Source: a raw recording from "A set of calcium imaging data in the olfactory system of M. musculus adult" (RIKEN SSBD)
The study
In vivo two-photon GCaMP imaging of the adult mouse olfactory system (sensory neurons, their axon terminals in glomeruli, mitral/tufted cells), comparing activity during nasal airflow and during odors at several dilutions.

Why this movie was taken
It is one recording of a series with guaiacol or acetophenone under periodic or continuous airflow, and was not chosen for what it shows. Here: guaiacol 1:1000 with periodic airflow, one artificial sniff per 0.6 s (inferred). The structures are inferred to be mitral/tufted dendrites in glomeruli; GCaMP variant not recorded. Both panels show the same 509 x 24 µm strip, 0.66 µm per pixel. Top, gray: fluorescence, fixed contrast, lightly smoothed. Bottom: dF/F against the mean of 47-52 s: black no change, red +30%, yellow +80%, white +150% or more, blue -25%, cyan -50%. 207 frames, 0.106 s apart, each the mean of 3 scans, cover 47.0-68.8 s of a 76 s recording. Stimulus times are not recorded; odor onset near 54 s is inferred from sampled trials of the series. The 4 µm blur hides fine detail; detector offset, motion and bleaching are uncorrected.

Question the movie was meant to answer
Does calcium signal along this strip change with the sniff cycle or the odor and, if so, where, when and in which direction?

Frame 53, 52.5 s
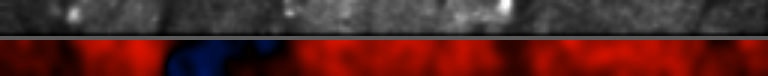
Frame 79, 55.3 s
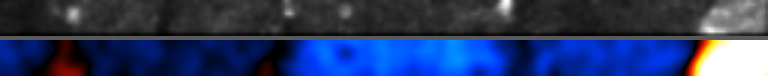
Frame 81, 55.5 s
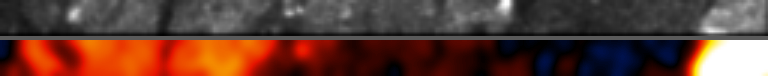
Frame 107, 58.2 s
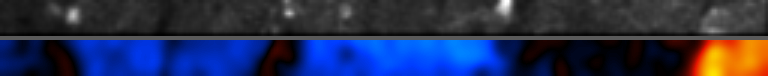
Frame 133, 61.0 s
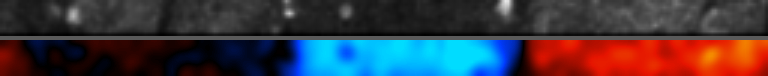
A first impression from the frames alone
Periodic airflow appears to mask or replace the center's guaiacol response. Seen here: the center's peaks during odor (31-38%) barely exceed its airflow peaks. The summary reports that in companion trials the same dilution under continuous airflow drives this center beyond +150%. If that holds, a glomerulus strongly airflow-driven at each sniff loses most of its odor response, while the weakly airflow-driven intervening glomerulus gains one. Inference: airflow and odor compete in the same sensory neurons or through sniff-locked inhibition, so mechanical drive would reshape the odor map rather than add to it.

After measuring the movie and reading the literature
Sniff airflow hides one glomerulus's odor response
One spot in a mouse's olfactory bulb that already lights up with every puff of clean air grew hardly any brighter when an odor was added to the puffs, in two of two recordings, although the same odor label in a steady air stream made it nearly five times brighter; why is not known, and a weaker odor dose may be part of it.

What is untested comes first: no delivered-dose trace, blank or sensory-terminal imaging exists, so the cause of what follows is inferred. Everything comes from one strip.

Each artificial sniff of clean air drives the central glomerulus strongly, from 0.12 to 0.31. When guaiacol joins the sniffs the peak becomes only 0.33 and the cycle mean does not rise, in two of two periodic movies. Under continuous airflow the region rests at 0.105 and guaiacol pulses of the same label take it to 0.49-0.53. All 16 periodic odor peaks lie below all 16 continuous ones, although 8 of the 16 exceed every pre-odor peak. The first reader's central observation is real and repeats. Part of the contrast is arithmetical: the periodic dF/F reference already contains the airflow response. Counted from the trough, the periodic rise is 0.41 of the continuous one.

Is this masking, or less odor? Probably both. Glomerulus F, with a large odor response, rises only 0.63-0.64 times as much under periodic flow, and 0.68 with acetophenone, so dose or gain is probably lower in that mode. With this factor, A and C simply add. The three regions with the largest airflow swing, D, B and E, fall 16-41% below addition in both pairs. The center is not at a ceiling, and a 1.3-fold brightness error between modes would not rescue it.

The odor does reach the center: its rhythm advances by 23 degrees, and at odor offset its airflow cycle nearly vanishes and returns over two to four sniffs while B goes on cycling. The simplest reading is that odor takes the place of the airflow drive there.

Several measurements speak against a general rule. The phase advance also occurs in A, C and F; B shows none and E is delayed. With acetophenone, A falls despite a small airflow swing. A max rule overpredicts E in movie 48 and C. A steep dose curve could also produce unequal losses. I therefore claim replacement, as a possibility, for the center only.

The claim that the intervening glomerulus gains a response only under periodic flow is wrong; its onset transient is about equal in both modes. Competition in the same sensory neurons is not shown: the signal is inferred to be mitral/tufted, so bulb inhibition would look alike.

The probable source, Iwata et al. 2017, could not be opened. The nearest paper opened, PMC5719977, reports masking of mitral-cell responses by background odors; what remains new is that pulsed airflow appears to act as such a background, unequally across neighbouring glomeruli.

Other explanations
Lower delivered odor alone (20%): for, F and A also fall; with thresholds or steep dose curves one dose drop could cut glomeruli unequally, and no PID trace exists. Against, strict proportionality at 0.64 predicts D mean 0.36 and 0.21-0.22 is seen; the phase advance and offset pause show that odor reached the center. A dose loss specific to the center's zone of the epithelium is not excluded.
dF/F baseline artefact alone (5%): for, F0 is doubled, and from the trough the ratios of B and E become 0.78-1.01; against, D stays at 0.41-0.42, below F at 0.70 measured the same way, and absolute peaks are lower in 16 of 16 cycles.
Indicator, detector or display ceiling (3%): against, the same region reaches 0.44-0.54 in other trials.
Sites within the best reading, not separable here: competition in the same sensory neurons (the reader's reading); lateral or sniff-locked inhibition in the bulb, which fits an offset dip seen in Con too (about 0.08-0.09). Acetophenone abolishing D's airflow cycles for the rest of the movie while E cycles fits either.
Trace odor in the 'clean' air acting as a background (10%): fits the same masking; no blank.

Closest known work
Nearest, PMC5719977 (opened): mitral cells imaged with odor on top of a continuous odor background; some backgrounds completely mask the target. Same: masking by existing drive in M/T output. Different, and left as new: the background is pulsed airflow, and the loss differs by glomerulus within one strip.
PMC3027679 (opened): rat bulb, deodorized airflow ON/OFF; 12 of 45 M/T cells air-sensitive, continuous flow gives no slow rhythm. Different: no test of odor and airflow summing in one glomerulus in the passages read.
PMC8691435 (opened): honey bee antennal lobe, odor added to air at constant flux; described as superposition, with air inhibition reversed by odor. Different: insect.
PMC7335155 (opened): antagonism between odors in mouse OSNs, odor with odor; a possible peripheral mechanism.
PMC13116878 (opened): basal glomerular map partly driven by airflow, called the background for odor processing; no masking test in passages read.
PMC7378796 (opened): sniff-locking of OSNs and M/T cells.
PMC4299258 (not available): mechanosensitivity through odorant receptors, known only by citation.

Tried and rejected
Ceiling: rejected. Motion: rejected for guaiacol movies (registration failed inside 44 because its pattern changed).
Projection, averaging or excerpt: each frame averages 3 scans and samples a 0.6 s cycle about 5.6 times, which blunts peaks alike in both modes; cycle means, which do not depend on this, give the same result. The 24 µm strip and single plane could mix neuropil of neighbours, but 187 of 188 columns agree. The dF/F projection does exaggerate the contrast, so absolute levels were used. The excerpt starts at 47 s, so earlier history is unseen. The onset (about 54.5-55.4 s) was excluded from the means; its cycles in Per are 0.31 and 0.25-0.29, so including it would not reveal a hidden large response.
Brightness change between modes: not excluded; the spot at x 72 is 1.3 times brighter in Con. It would explain much of the 0.64 factor but not D.
Airflow amplitude against rise ratio: Spearman -0.77 (p 0.07) and -0.94 (p 0.005) over 6 regions using relative modulation, -0.80 and -0.75 over columns with Con rise >0.03; regions and columns are not independent, and F's relative modulation (0.58) is close to E's (0.62-0.64), so F is 'weakly driven' only in absolute terms.
Rejected: neighbour gains a response only in Per; D phase equals Con odor phase in general; acetophenone as a summation test for D.

